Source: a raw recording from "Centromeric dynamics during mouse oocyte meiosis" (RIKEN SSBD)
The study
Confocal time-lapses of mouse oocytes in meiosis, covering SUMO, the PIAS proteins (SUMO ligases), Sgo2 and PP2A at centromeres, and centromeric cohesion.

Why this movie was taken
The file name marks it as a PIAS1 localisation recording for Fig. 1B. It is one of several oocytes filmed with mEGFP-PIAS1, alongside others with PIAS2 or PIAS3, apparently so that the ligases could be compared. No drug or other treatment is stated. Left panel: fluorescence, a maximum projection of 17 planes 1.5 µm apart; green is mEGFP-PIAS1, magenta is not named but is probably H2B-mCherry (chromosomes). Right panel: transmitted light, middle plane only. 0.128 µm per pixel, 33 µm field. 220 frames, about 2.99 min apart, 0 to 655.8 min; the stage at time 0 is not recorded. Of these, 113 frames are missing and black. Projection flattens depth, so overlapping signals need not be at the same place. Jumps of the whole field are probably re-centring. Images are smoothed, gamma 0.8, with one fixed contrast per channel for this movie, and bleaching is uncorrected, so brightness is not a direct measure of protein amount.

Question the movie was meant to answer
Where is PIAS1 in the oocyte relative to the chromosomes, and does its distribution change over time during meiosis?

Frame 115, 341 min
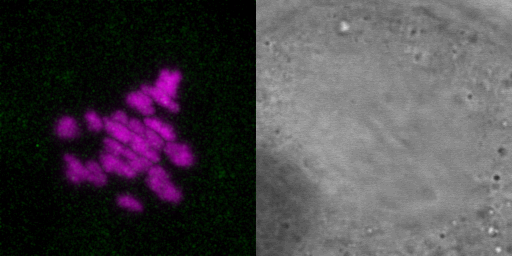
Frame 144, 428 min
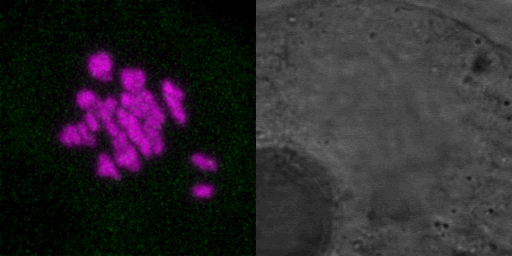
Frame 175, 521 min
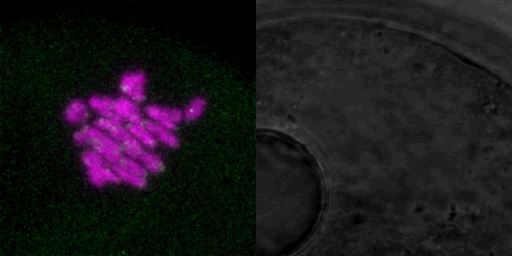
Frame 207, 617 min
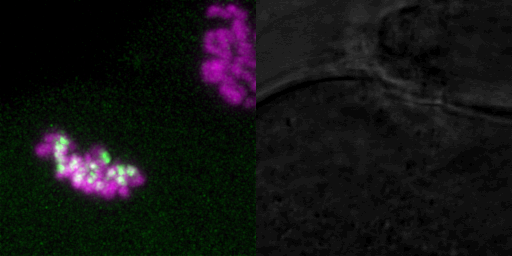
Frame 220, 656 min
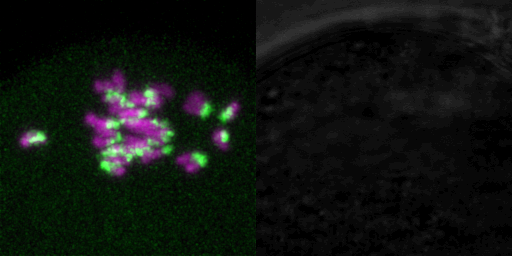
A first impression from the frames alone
PIAS1 strengthens into foci on the oocyte's chromosomes but is lost from the polar body's. Seen: both sets carry PIAS1 speckles during anaphase I (542-560 min). By 596 min the polar body's set has lost them, and by 617 min the oocyte's set carries bright foci about 1 µm wide, while the H2B-like signal stays strong on both. Inference: the two sets come from the same plate, so the difference probably lies in the cytoplasm they inherit. Candidates are PIAS1 supply, new translation, or kinase and phosphatase activity. Depth alone is unlikely to remove one channel while the other stays bright. The notes report the same lack of foci in the polar body of a second oocyte.

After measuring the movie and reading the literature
Polar-body chromosomes lose PIAS1 while egg chromosomes gain it
In three of three dividing mouse eggs, both chromosome sets carried similar specks of the SUMO-attaching enzyme PIAS1 as they separated, but later one set, the one in the small sister cell (polar body), had faded to background while the other was several-fold brighter; the cause was not tested.

What cannot be tested here comes first: no centromere marker, activity sensor, photobleaching or endogenous stain exists, so the finding is a localisation result without a demonstrated cause.

When the first meiotic division ends, two chromosome sets from one plate enter very different cells. In all three PIAS1 oocytes that divide, both sets acquire PIAS1 to similar levels and later one is at background while the other is bright. The whole sequence is visible for both sets only in L11. There the polar set is at first the brighter; at frame 188 the PIAS1-to-H2B ratios are equal, 0.138 and 0.141; by 617 min they are 0.018 and 0.52. H2B stays strong on both, and the trends are opposite, so focus and bleaching do not explain it. Edge clipping does not either: no equal-area cut through a bright set looks like the faded one. Maximum projection does matter for the early phase: the L11 polar set spreads over nearly twice the area while its summed signal is steady, so real loss begins later than it appears, and weak specks persist at 596 min.

L5 shows equality at anaphase and absence on the polar set 90 min later, without the interval. PIAS3 L4 ends alike, but its polar set hardly gains at first. L1 does not divide and PIAS2 is too dim.

L13 is the most informative and the least simple. The daughter followed appears to be an oversized polar body, radius 16-23 µm against 33-34 µm for the parent, though this outline measure is rough. Its chromosomes first gain PIAS1 in sum until about frame 205, then fall to their metaphase baseline by 214, with diffuse PIAS1 unchanged. So a polar body can recruit PIAS1, and can lose it without bulk depletion. The other set is intensely labelled but seen only at the frame edge. This speaks against simple shortage and for a difference in compartment state, plausibly the oocyte's entry into meiosis II, but it is one oocyte and its longer retention would also fit a larger supply.

The source is probably Ding et al. 2018, cited by PMC12436617 for SUMO and PIAS in cohesin maintenance after anaphase I. It could not be read, so the oocyte's enrichment is probably known and the polar-body loss unverified there. No search returned the asymmetry. Polar bodies are not expected to progress like oocytes, so the result is real but not startling. Endogenous PIAS1 staining, a CDK1 sensor and forced equal division would test it.

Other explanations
1. Too little free PIAS1 in a small polar body, about 0.2. For: diffuse green is somewhat lower in the L11 polar body (about 4-7 versus 6-14) and nearly dark in PIAS3 L4 (about 2-5 versus 13-16); the larger L13 polar body keeps foci longer. Against: L13's foci vanish with diffuse green unchanged (n = 1).

2. Polar-body deterioration or chromatin loosening, about 0.12. For: spreading chromatin and a vacuolated look in L11. Against: distinct chromosomes at 207; L13's daughter looks intact.

3. Projection, focus, clipping or bleaching, about 0.04. Against: H2B strong on both, opposite trends, both sets in view at 191-200 in L11, and the clipping test.

4. No new mEGFP-PIAS1 translated in the polar body as the sole cause, about 0.04: explains absent gain, not loss.

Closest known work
Nearest opened: PMC12436617, citing Ding 2018 for SUMO/PIAS in cohesin maintenance after anaphase I. Same: pathway and period. Left as new: the paired polar-body versus oocyte comparison, which the matched passages do not make.
PMC8206635 (opened): review, SUMO2/3 at the centromeric region in MI and MII mouse oocytes; no PIAS1 or polar-body set in the passages read.
PMC9194678 (opened): SUMO at pericentromeric heterochromatin in maturing oocytes; polar body only a stage marker.
PMC8013787 (opened): no SUMO matches in the passages returned.
PMC7617652 (opened): no match for SUMO or Ding.
PMC5222697, PMC6679583 (listed only): PIAS and SUMO in C. elegans oocyte meiosis; different organism.

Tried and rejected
H2B bleed-through: rejected, metaphase I chromatin is near cytoplasm level. Bleaching: rejected, opposite trends. Loss of focus: rejected, H2B stays. Frame-edge clipping: tested by equal-area cuts and rejected. A hand-placed cytoplasm box (end of) overlapped chromatin and was replaced by the masked grid in a check. PIAS3 polar-body masks after frame 206 pick up cortical green and were not used. Circle fits for L11 (207 distorted; 217 and 220 give 25-28 µm) and L5 frame 194 (26 µm) are smaller than the 32-37 µm of other oocyte outlines, so outline radius is only a rough guide to size. "Lost by 596 min": rejected, complete by 617 min. PIAS2 L1: too noisy. L1: no anaphase. L13 left-set values at 208-214 vary with how much is in view (d 82, 21, 72).

